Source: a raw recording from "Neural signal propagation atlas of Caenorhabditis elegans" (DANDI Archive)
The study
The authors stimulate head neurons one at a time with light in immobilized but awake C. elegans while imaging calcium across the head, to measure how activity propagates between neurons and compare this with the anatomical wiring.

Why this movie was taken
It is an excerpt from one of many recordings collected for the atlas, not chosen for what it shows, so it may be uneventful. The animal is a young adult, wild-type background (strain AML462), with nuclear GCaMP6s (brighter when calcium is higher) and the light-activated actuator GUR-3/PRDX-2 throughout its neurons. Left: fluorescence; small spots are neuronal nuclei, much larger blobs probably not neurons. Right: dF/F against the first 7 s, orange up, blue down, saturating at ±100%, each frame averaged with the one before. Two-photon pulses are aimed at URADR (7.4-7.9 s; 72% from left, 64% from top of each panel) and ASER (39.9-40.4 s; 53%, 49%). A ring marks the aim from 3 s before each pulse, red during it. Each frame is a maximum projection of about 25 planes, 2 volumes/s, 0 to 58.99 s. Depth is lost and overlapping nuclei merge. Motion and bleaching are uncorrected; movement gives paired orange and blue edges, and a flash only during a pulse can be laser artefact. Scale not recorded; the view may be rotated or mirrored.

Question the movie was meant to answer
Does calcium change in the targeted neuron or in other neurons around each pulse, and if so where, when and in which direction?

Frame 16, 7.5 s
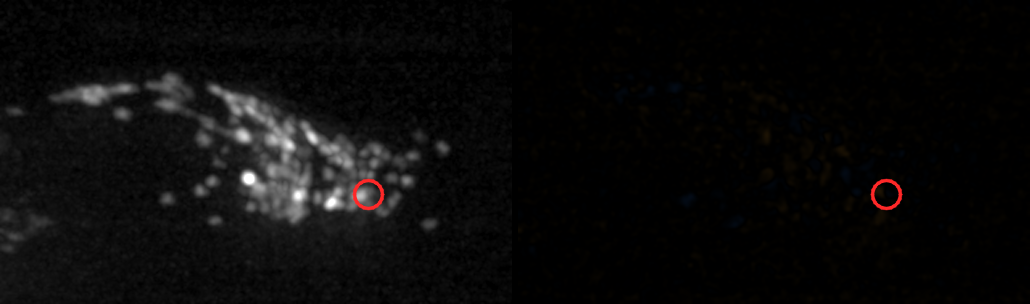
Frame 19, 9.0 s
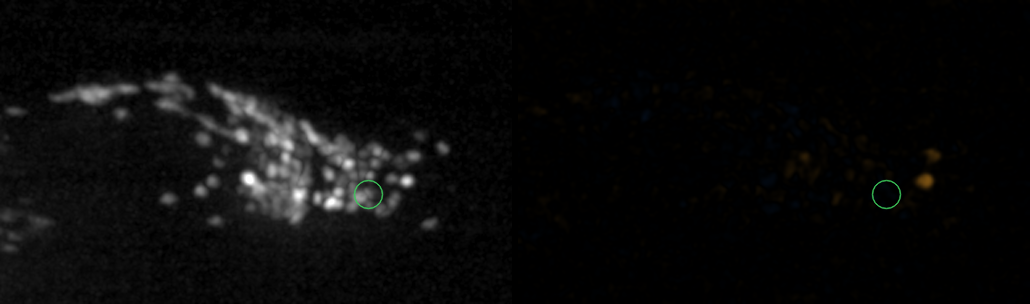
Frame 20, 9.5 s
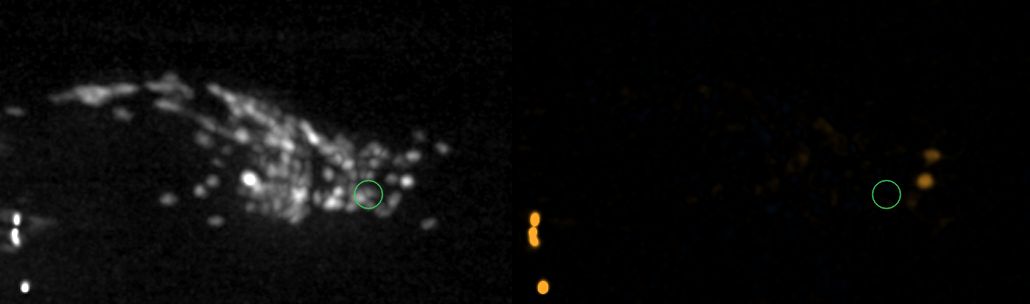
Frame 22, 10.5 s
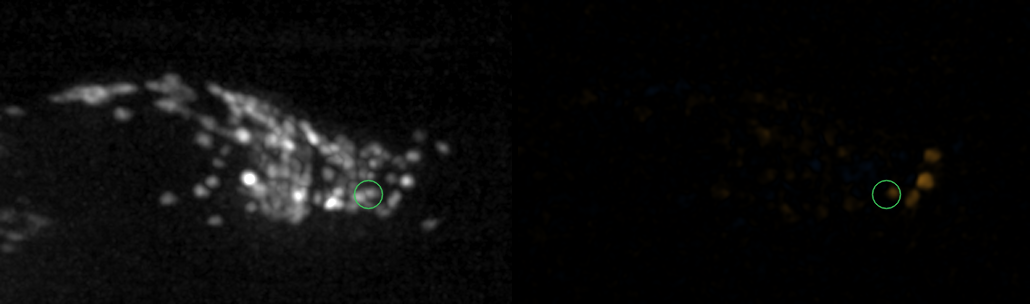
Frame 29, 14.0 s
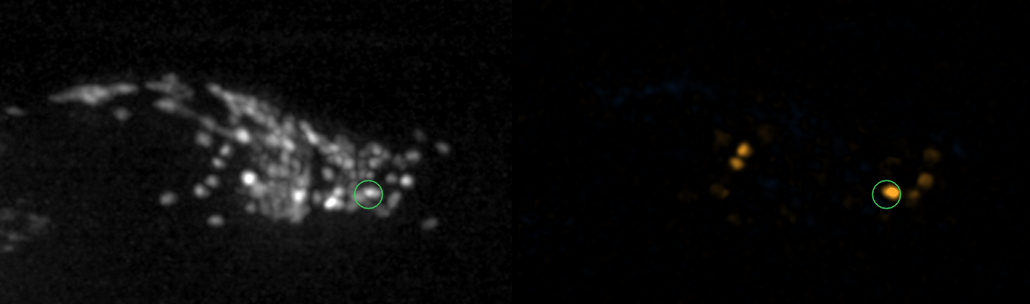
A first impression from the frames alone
Nose-end neurons respond before the targeted neuron, and response order does not follow distance from the aim. Frames: the two farther nose-end neurons are clearly up by 8.5-9.0 s. The nearer, third neuron builds at 9.5-10.5 s. The nucleus at the URADR aim rises only from about 10.0 s and saturates near 13 s. A simple relay from the target predicts the target first, and peroxide or light spreading outward from the aim predicts near cells before far ones. Neither matches. Inference: URADR's graded output may precede its nuclear calcium, the first pair may be another cell's direct targets, or the late nucleus may be a follower rather than URADR.

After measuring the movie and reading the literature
Nose-end neurons respond before a neuron beside the laser
After one half-second laser pulse in a worm's head, two neurons near the nose brightened within about a second, 1.5 to 2 s before a nucleus inside the aiming ring, but the laser's own glow fell on a neighbouring nucleus with no clear response, so the late nucleus may not be the cell that was hit.

The decisive tests could not be run: the movie is a depth projection, the identities of the nuclei in the ring are not given, and there is no second URADR pulse. What follows is one pulse in one animal.

The pulse was followed by a sequence of calcium rises at the nose end of the head. Two nuclei 39 and 63 px from the aim rose at 8.0-8.5 s. A dimmer third rose at about 9.5-10.5 s. A nucleus in the aiming ring rose at 10.0 s and reached +228% at 13 s. The first pair leads the ring nucleus by 1.5-2 s, or three to four volumes. The third nucleus is not separable from it in time. Shifts are at most 0.3 px, nothing is clipped or repeated, and the measurement avoids the panel's frame averaging. Projection could have hidden an early rise under a brighter cell, but the nucleus's dark flank starts at the same frame.

The weak step is calling the ring nucleus the target. The laser makes tissue glow, and here the glow sits on a brighter nucleus one nuclear diameter to the left. At the late responder's position it is 5% of the peak, indistinguishable from noise. In 10 of 10 other pulses it was 22-91%. My preferred reading, about 60%, is that the late nucleus was a follower or a weakly hit neighbour. Several facts weigh against this. A flash 10 px from the responder is not unusual: worm 63 gave 11 and 14 px. The ring centre lies between the two nuclei. The glowing nucleus shows no clear calcium response. Some depths may have been imaged just after the pulse ended.

The rival, about 25%, is that the late nucleus is URADR and its output outran its nuclear signal. Slow rises at the aim are ordinary here (ASER 2.1 s, RMDDR 5.0 s), and in 1 of 5 other movies an aim nucleus that did glow rose about 3 s after a neighbour; a second movie is marginal and a third ties. Stray excitation and coincidence remain possible on one pulse.

The nearest paper is the source. It requires an autoresponse and describes transmission with causal kernels driven by the target's calcium. I found no passage on URADR stimulation or on followers leading targets; figures and supplement were unavailable. Two searches and TWISP passages gave no order analysis.

Seen: the local order, and the mismatch between glow and responder. Untested: which cell was URADR, and how the signal travelled. The claim that the targeted neuron responds after its followers is not established.

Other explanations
1. T is URADR, directly stimulated with a slow nuclear rise, and its output reached A and B first (about 25%). For: slow aim-nucleus rises are common (ASER 2.1 s, RMDDR 5.0 s); in worm 1 a nucleus that did flash (91% of peak) rose about 3 s after a neighbour. Against: no flash at T; A and B are read with the same nuclear indicator, so nuclear lag alone does not explain the order.
2. A and B excited directly by stray light, the beam path or lit processes (about 10%). For: fast, near-synchronous. Against: no flash on A, none clear on B; silent after the ASER pulse, though that aim was farther away.
3. Coincidence of spontaneous activity (about 5%). For: a single pulse. Against: their only clear event in 59 s starts within about 1 s of the pulse; few steps elsewhere.
4. Movement, clipping, averaging or projection masking of T's onset: tested and not supported.
5. Peroxide or light spreading outward from the aim: local order runs against it, but depth is unknown.

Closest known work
Nearest: PMC10632145 (opened, passages). Same dataset, stimulus and indicator; reports propagation beyond wiring, sub-second signalling and variable responses, and says most close neighbours of targets do not respond. Left as new: a measured local order in one URADR trial, with the flash on a different nucleus from the one that rises in the ring.
PMC11228852, TWISP (opened, passages). Same strain; AIYL stimulation gave large responses in AIYL, AIMR and AIML without known direct AIY-AIM synapses; GUR-3/PRDX-2 mechanism uncertain. No order analysis in passages read.
PMC9521893 (listing only, not opened): I2 neurons sense peroxide through GUR-3; relevant only if A and B are such cells, which is unknown.

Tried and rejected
- Motion, repeated frames, clipping, averaging as cause: rejected.
- Projection hiding an earlier rise of T: rejected by the dark-flank trace, same 10.0 s onset.
- A hidden earlier responder inside the ring: no sustained rise from 8.0 s until 10.0 s; a small z 3.2 patch at 9.5 s lies at (372,203). The same search finds T at z 20. A dim nucleus under a brighter one would be missed.
- Third nucleus before T: not resolved.
- My first version said RMDDR had almost no flash and seven of ten other aims flashed; the uniform test replaced this: RMDDR's flash is weak but on its responder, and all ten have some flash at the late spot.
- Automatic onset search missed or mistimed some targets (RMDDR, worm 63); hand-placed traces used.
- Worm 63: flash and response inseparable. Worm 75: responses too weak.
- Naming A, B, C: not possible from this file.

